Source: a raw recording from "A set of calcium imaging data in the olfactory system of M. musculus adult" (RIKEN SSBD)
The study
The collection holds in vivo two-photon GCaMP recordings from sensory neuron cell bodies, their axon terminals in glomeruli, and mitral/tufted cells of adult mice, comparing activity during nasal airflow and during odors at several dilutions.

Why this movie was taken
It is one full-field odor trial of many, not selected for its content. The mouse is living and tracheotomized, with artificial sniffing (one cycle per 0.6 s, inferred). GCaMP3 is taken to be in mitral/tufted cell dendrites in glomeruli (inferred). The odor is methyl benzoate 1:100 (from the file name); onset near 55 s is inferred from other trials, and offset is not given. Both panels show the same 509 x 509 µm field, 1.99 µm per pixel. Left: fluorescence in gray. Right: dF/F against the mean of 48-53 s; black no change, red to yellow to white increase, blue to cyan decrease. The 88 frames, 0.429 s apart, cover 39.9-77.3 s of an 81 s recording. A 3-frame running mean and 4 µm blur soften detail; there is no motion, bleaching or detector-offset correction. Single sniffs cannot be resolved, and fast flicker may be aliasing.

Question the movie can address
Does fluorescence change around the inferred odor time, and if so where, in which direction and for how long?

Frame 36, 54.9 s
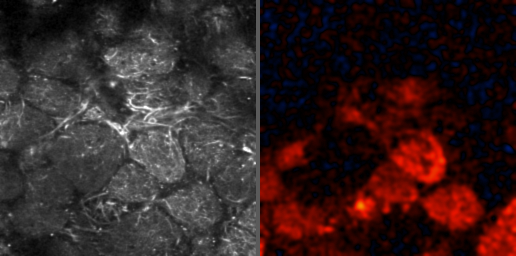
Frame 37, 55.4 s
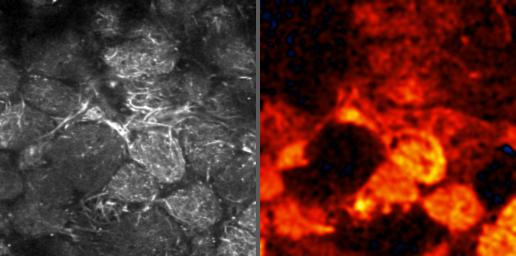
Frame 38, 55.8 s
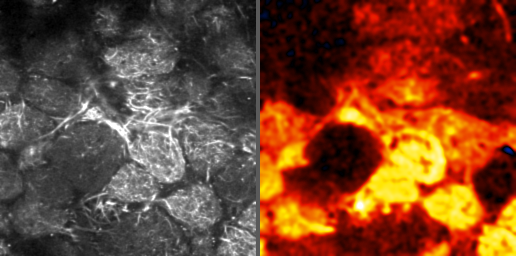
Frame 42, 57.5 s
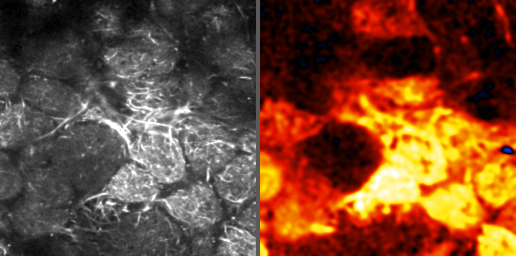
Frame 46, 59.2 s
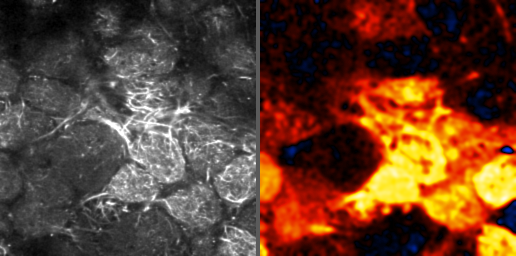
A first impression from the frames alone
A whole glomerulus starts more than a second late, rivals the strongest, then shuts off while its neighbours stay active. Seen: at 54.9-55.8 s this glomerulus is dark, with faint below-reference patches, while its neighbours light up. It fills to a sharp border from about 56.7 s, peaks at 58.8-59.2 s, and is nearly off by 64.4 s, about 3 s before the shared collapse. The notes report the same time course in two other trials. Its rapid clearing suggests that GCaMP3 decay alone does not explain the sustained signals next door. Inference: the odor may reach threshold late at a low-affinity receptor, early inhibition may gate the tufts and then lift, or a slowly forming contaminant or enzymatic product of the odor may be the real ligand. Nasal mucus enzymes are known to convert some esters.

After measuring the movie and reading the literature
One smell-processing unit answers two seconds late
In one mouse smelling methyl benzoate, one of 13 clearly responding regions lit up about 1.7 to 1.9 seconds after the rest and then faded over several seconds while nine others stayed active, in all three trials available.

Most of this field answers methyl benzoate almost together. Of 13 regions that clearly respond in every trial, 11 reach half-peak within about half a second of each other, one dim region lags by 0.4-0.8 s, and one glomerulus at the right edge lags by 1.7-1.9 s, in 3 of 3 trials. In the main movie that glomerulus reaches half-peak at 57.2 s, peaks near +138% at 58.8 s, and is down to a tenth of peak at 64.4 s, three seconds before the shared collapse.

The event is real. It is 75-88 times baseline noise, drift is below 0.4 pixel, and its latency is uniform inside to within 0.1 s and steps at the border, so it acts as one unit rather than a spreading wave. Frame averaging, blur and excerpting cannot make it: they treat all regions alike, and the two panels agree. But this is one glomerulus in one animal, with one odor and dilution, so specificity is untested.

Several measurements narrow the first description. The early end is not special: 4 of 13 regions are largely off by 64.4 s. The ending is a fade with a time constant of 2-3 s, not a shut-off. The early 'below-reference' patches are within noise, although a dip under about 4% could have been missed. The first part of its rise is probably light from surrounding tissue.

The recheck also found something the first reader did not report. Across a dark seam, a small edge region responds early and strongly, falls to half at 57.5-57.8 s, just as the late glomerulus reaches half-peak, and then stays below baseline, in 3 of 3 trials. This looks like a hand-over, but it is timing alone; the late glomerulus later fades while that region is still silent.

The cause is not shown. I give slow, then adapting, sensory drive the lead at about 42%, because glutamate imaging has shown such input differing between glomeruli (PMC8059884). Inhibition that lifts follows at about 28%, helped by the reciprocal neighbour. Nasal conversion is less likely: measured ester delays are 50-200 ms, and sensitivity differences only tens of ms (PMC13684750); the latter also counts against simple low affinity. A slow contaminant remains possible.

The record does not mention this, and the probable source, Iwata et al. 2017, could not be opened. Varied glomerular time courses are known; what is left as new is the size of this delay in a single glomerulus and the opposite course beside it. Axon-terminal imaging and dilutions in the same field would decide.

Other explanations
1. Local or lateral inhibition gates the tufts early and then lifts, about 28% (raised after recheck). For: the adjoining early region falls as this one rises, 3 of 3 trials, as release from inhibition would look. Against: timing overlap is correlation only; this glomerulus itself fades while that region stays silent; no significant dip precedes the rise. The dip test is weak: subtracting 15% of the surround leaves -0.035 in single frames of one trial, below its 3-SD limit of 0.040, and the same kind of measure found a known small decrease at 3 SD in only 2 of 3 trials. Shunting without a dip, or a dip under about 4%, is not excluded. PMC8059884 sees little MT suppression independent of input.
2. Slowly formed metabolite or minor contaminant as the real ligand, about 12%. For: ester-to-acid conversion gives delayed glomerular responses in PMC13684750. Against: delays of 50-200 ms there, roughly ten times shorter, and a product should last as long as the odor. Slow contaminant wash-in is weakly limited.
3. Receptor-level antagonism or a mixture of these, about 12%. PMC7335155 shows antagonism for odor mixtures, not for one odor over time.
4. Motion, focal shift, bleed-through or display artefact, about 4%: small drift, no saturation, sharp border, repeat. The first 10-15% of rise is probably spread from surrounding neuropil (9-19% of the ring at 55.4-55.8 s).
5. Slow GCaMP3, about 2%: neighbours with the same sensor rise and collapse in under about 1.5 s.

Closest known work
Nearest: PMC8059884 (opened, passages). Same: glomerulus-specific slow, facilitating, adapting or biphasic input to mitral/tufted dendrites during seconds of odor. Differs: 2-4 s presentations, other glomeruli. Left as new: one glomerulus about 1.7 s late, then fading during odor, beside a region with the reverse course.
PMC13684750 (preprint, passages). Same: delayed glomerular responses to esters through nasal enzymes. Differs: 50-200 ms, awake mice, acid-tuned glomeruli; passages read do not cover methyl benzoate.
PMC6397951 (passages). Same: glomerulus-specific latency and varied time courses. Differs: juxtaglomerular cells, 0-150 ms.
PMC6768483 (passages). Same: rise time varies with region and odor. Differs: gradual trends in OSN signals.
PMC6597857 (passages). Same: MT responses later and more varied than OSN. Differs: within one inhalation.
PMC4672005 (passages): latency shifts of ms. PMC11908152 (passages): non-monotonic MT glomeruli with concentration. PMC7335155 (passages): OSN antagonism. PMC3610170 (passages): not informative.
Not opened: Spors et al. 2006 and Nagashima and Touhara 2010, recalled and not returned by search.

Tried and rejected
Lateral motion: rejected (at most 0.35 px); axial shift not measured, made unlikely by the sharp border and repeat. Saturation, duplicate frames: none in the region. Spreading wave: rejected. Processing: the 3-frame mean blurs edges by about 0.64 s each way but delays all regions equally; the 4 um blur applies to the colour panel, and the delay is the same in the grey panel; the movie is one focal plane, not a projection. Excerpting: the odor period lies inside the excerpt. Early suppression: not significant, but the test is weak. Sensor decay removed with an assumed 0.6 s constant: drive peaks 58.0-58.4 s versus 55.8-56.2 s. Baseline correlations: inconsistent between trials. 'Only glomerulus to end early': rejected, 4 of 13.

